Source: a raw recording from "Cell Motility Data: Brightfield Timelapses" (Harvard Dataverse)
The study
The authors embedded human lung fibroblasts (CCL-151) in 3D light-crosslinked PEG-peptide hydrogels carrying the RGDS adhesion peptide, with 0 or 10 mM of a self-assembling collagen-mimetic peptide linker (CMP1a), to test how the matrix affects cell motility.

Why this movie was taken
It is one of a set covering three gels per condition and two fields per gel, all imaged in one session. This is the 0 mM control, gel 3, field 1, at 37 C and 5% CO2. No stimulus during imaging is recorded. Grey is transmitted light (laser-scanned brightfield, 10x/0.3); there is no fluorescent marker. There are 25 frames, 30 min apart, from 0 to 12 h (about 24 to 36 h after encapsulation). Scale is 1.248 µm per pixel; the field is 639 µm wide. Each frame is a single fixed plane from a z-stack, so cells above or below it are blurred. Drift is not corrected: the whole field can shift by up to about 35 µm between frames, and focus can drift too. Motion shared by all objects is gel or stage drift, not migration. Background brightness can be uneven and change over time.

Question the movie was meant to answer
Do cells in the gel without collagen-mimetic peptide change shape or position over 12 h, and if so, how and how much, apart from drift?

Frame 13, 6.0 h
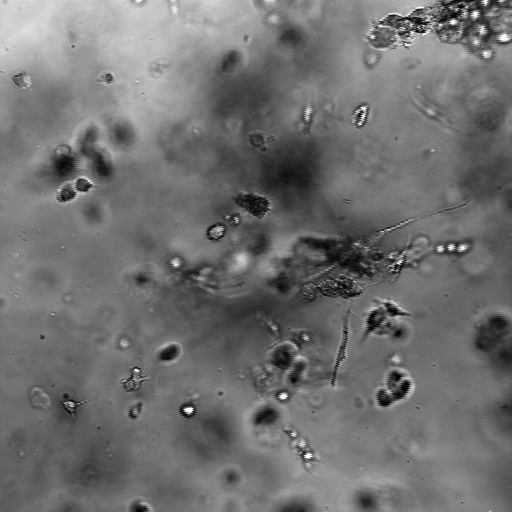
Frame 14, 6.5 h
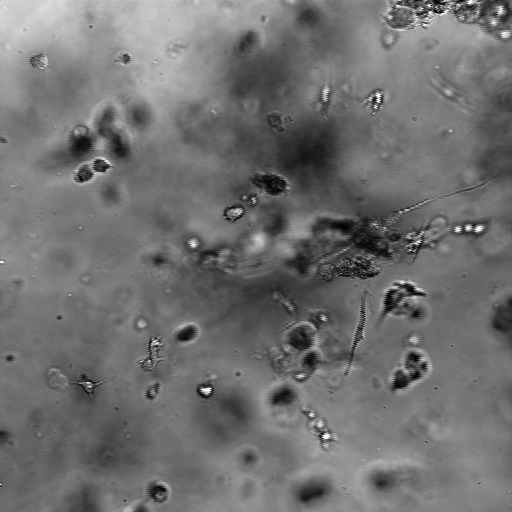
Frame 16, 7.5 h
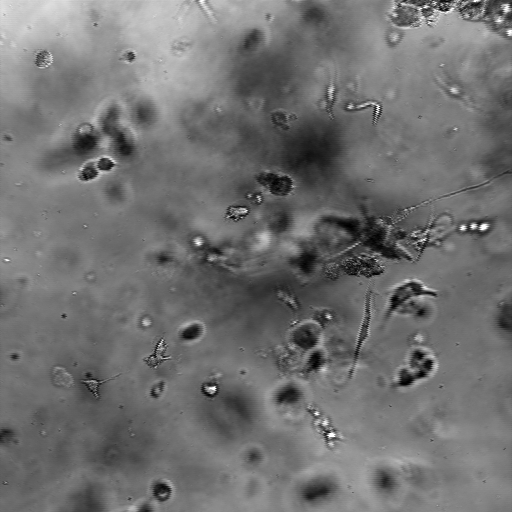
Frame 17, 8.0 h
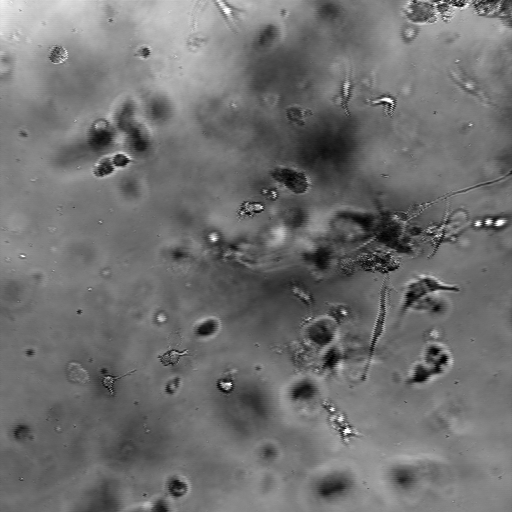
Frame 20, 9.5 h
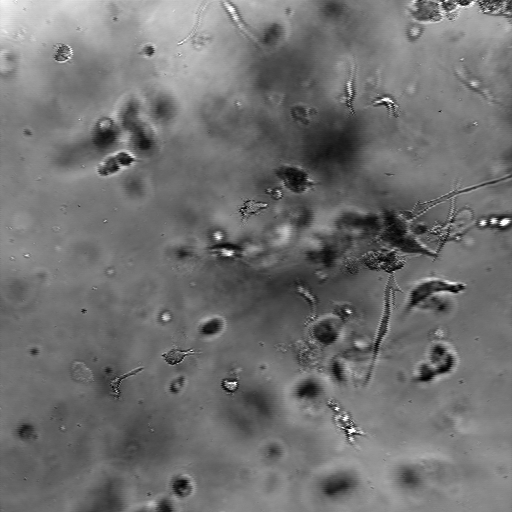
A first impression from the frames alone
The migrating cell stalls beside an elongated neighbour, withdraws the arm on that side and ends roughly parallel to it. Seen: after its runs to 6.0 h, the cell stays bent from about 7.0 to 11.5 h within a few tens of µm of an upright spindle cell. One arm points toward that neighbour. This arm is gone by 12.0 h, and the remaining rod lies roughly along the neighbour's axis. The notes explain the stall by competition between two fronts but do not consider the neighbour. Known: fibroblasts can retract and repolarise on contact (contact inhibition of locomotion) and can respond to strain that neighbours make in a matrix. Inference: the neighbour, or gel strained by it, may have decided which front lost. A bent gap in the gel, or chance in a single event, explains it as well.

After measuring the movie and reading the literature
Stalled fibroblast drops arm facing its neighbour
In one movie, one lung fibroblast stopped with two arms, pushed one towards a nearby cell and pulled back at least twice, then moved off along the other; whether the neighbour caused this could not be tested.

The decisive tests could not be run: the true gap in depth, strain in the gel, and the rate of arm loss near versus far from neighbours. So the cause is undecided. What follows is one cell in one movie.

Seen: after drift removal a fibroblast travelling at about 23 um/h slows to about 4 um/h net from 6.5 to 11.5 h. It sits bent, one arm reaching left towards an upright spindle cell, one down. By 12 h the left arm is gone and the body is a rod along the old lower arm, 8-15 degrees from the neighbour's axis.

The first reader's account needs two corrections. The left arm is not simply held and dropped: it withdraws clearly twice, after 7.5 h and 9.0 h, by about 16 and 12 um, regrows, and is then lost. A third peak is too weak to count. And the end axis is not a new alignment, since the cell lay within about 25 degrees of vertical before the left arm formed.

Did the neighbour decide? At its closest the tip was about 6-10 um from the neighbour in projection, and it turned back in 2 of 2 clear cycles. Of 3 arms examined pointing at a nearby neighbour, 2 were lost (this one and one in a 10 mM gel, whose neighbour is at another depth) and 1 was kept. Away from close neighbours I found 2 examples of arm loss or fading, earlier in this cell and in another 0 mM gel, both imperfect controls. These were picked by eye, and five in all give no rate.

One of my own arguments failed. I had taken both arms shortening together as a sign of whole-cell contraction, but that correlation runs from -0.03 to 0.99 depending on how tips are defined. I have dropped it. Focus also drifts: steps in arm length track the sharpness of one of three reference objects. A single plane could therefore have produced the faint tips and the apparent gap; the final loss, with the body lengthening downward, is harder to explain so.

Regrowth after withdrawal and the pre-existing axis still favour intrinsic arm competition (about 55%) over repulsion (20%), gel strain or a gap (15%) and defocus (10%). These are judgements, not measurements.

Nearest known: arm competition in branched macrophages and endothelial cells on networks (opened). PEG-gel fibroblast motion is published with interacting cells excluded, and contact inhibition is classical. The source paper could not be opened. What is left as new is one descriptive example.

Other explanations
1. Contact or very short-range repulsion by the neighbour, about 20%. For: projected gap 6-10 um at closest; withdrawal in the next frame in 2 of 2 clear cycles; in Day1_10mMCMP1a_Gel3_Image2 a thin arm reaches about x 295 near a blurred cell at about 304 in frame 22, is gone by frames 23-24, and the cell leaves along its other arm. Against: no contact seen; the arm regrew; no obvious neighbour response; that second neighbour is at another depth and end axes differ by about 30 deg (35 vs 5); a lower-left cell here keeps an arm pointing at a neighbour about 25 um away for about 3 h.
2. Neighbour-strained gel, or a gap or obstacle in the gel, about 15%. The neighbour appears about 1.5 px nearer the cell at frames 15-17, but a faint object beside it shifts 0.4-0.9 px, focus changes and match is about 0.7, so this is not evidence of pulling. Re-entry along about the same line fits a gap.
3. Defocus: the arm tilts out of the plane rather than shortening, about 10%, raised after a check. One of 3 reference objects shows focus steps tracking arm steps (-0.80); 2 of 3 do not, and neighbour sharpness rises almost smoothly across frames 16-20. It could explain the faint tips at frames 17-18 and the third peak; less so the final loss, when the body lengthens downward.

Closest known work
PMC12757058 (opened, passages), nearest: branched macrophages and endothelial cells on hexagonal networks choose direction by competition between protrusions with seesaw oscillations. Same: a losing arm extends and withdraws before a decision. Differs: other cells, a patterned network; a seesaw is not established here.
PMC3857815 (opened, passages): human dermal fibroblasts in PEG gels are multipolar and move by elongation, attachment, translocation and rear release. Same: fibroblasts in synthetic PEG gel. Differs: interacting cells were excluded from its tracking.
PMC2927909 (opened, passages): contact inhibition of locomotion review; protrusion collapse and repolarisation after contact, possibly through filopodia at long range. Same: proposed sequence. Differs: contact is not shown here.
PMC7265309 (abstract only): microtubules control protrusion retraction in dendritic cells.
PMC7374753 (abstract only): force-exerting lateral protrusions of fibroblasts on fibres.
Left as new: only one descriptive example of arm probing and loss near a neighbour in this PEG gel, with no tested cause.

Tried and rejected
Shared shortening of both arms: withdrawn, r ranges -0.03 to 0.99 with tip definition. The permutation p of 0.007 there applies to the eye-read series only and is not used. Seesaw in frames 20-25: -0.54 by eye, 0.11, -0.36 and -0.44 by mask, 5 steps, not established. Three cycles: reduced to two. Neighbour pulled towards the cell: within registration and focus error. Acquired parallel alignment: not supported, the axis was near vertical beforehand; an 8-15 deg match has roughly a 10-17% chance for random planar axes. First segmentation leaked after frame 15, replaced by background-subtracted masks, whose lowest threshold also leaks in late frames. The split into two rods in Day1_0mMCMP1a_Gel2_Image1 frames 11-17 was not used; it may be a division or two cells separating.

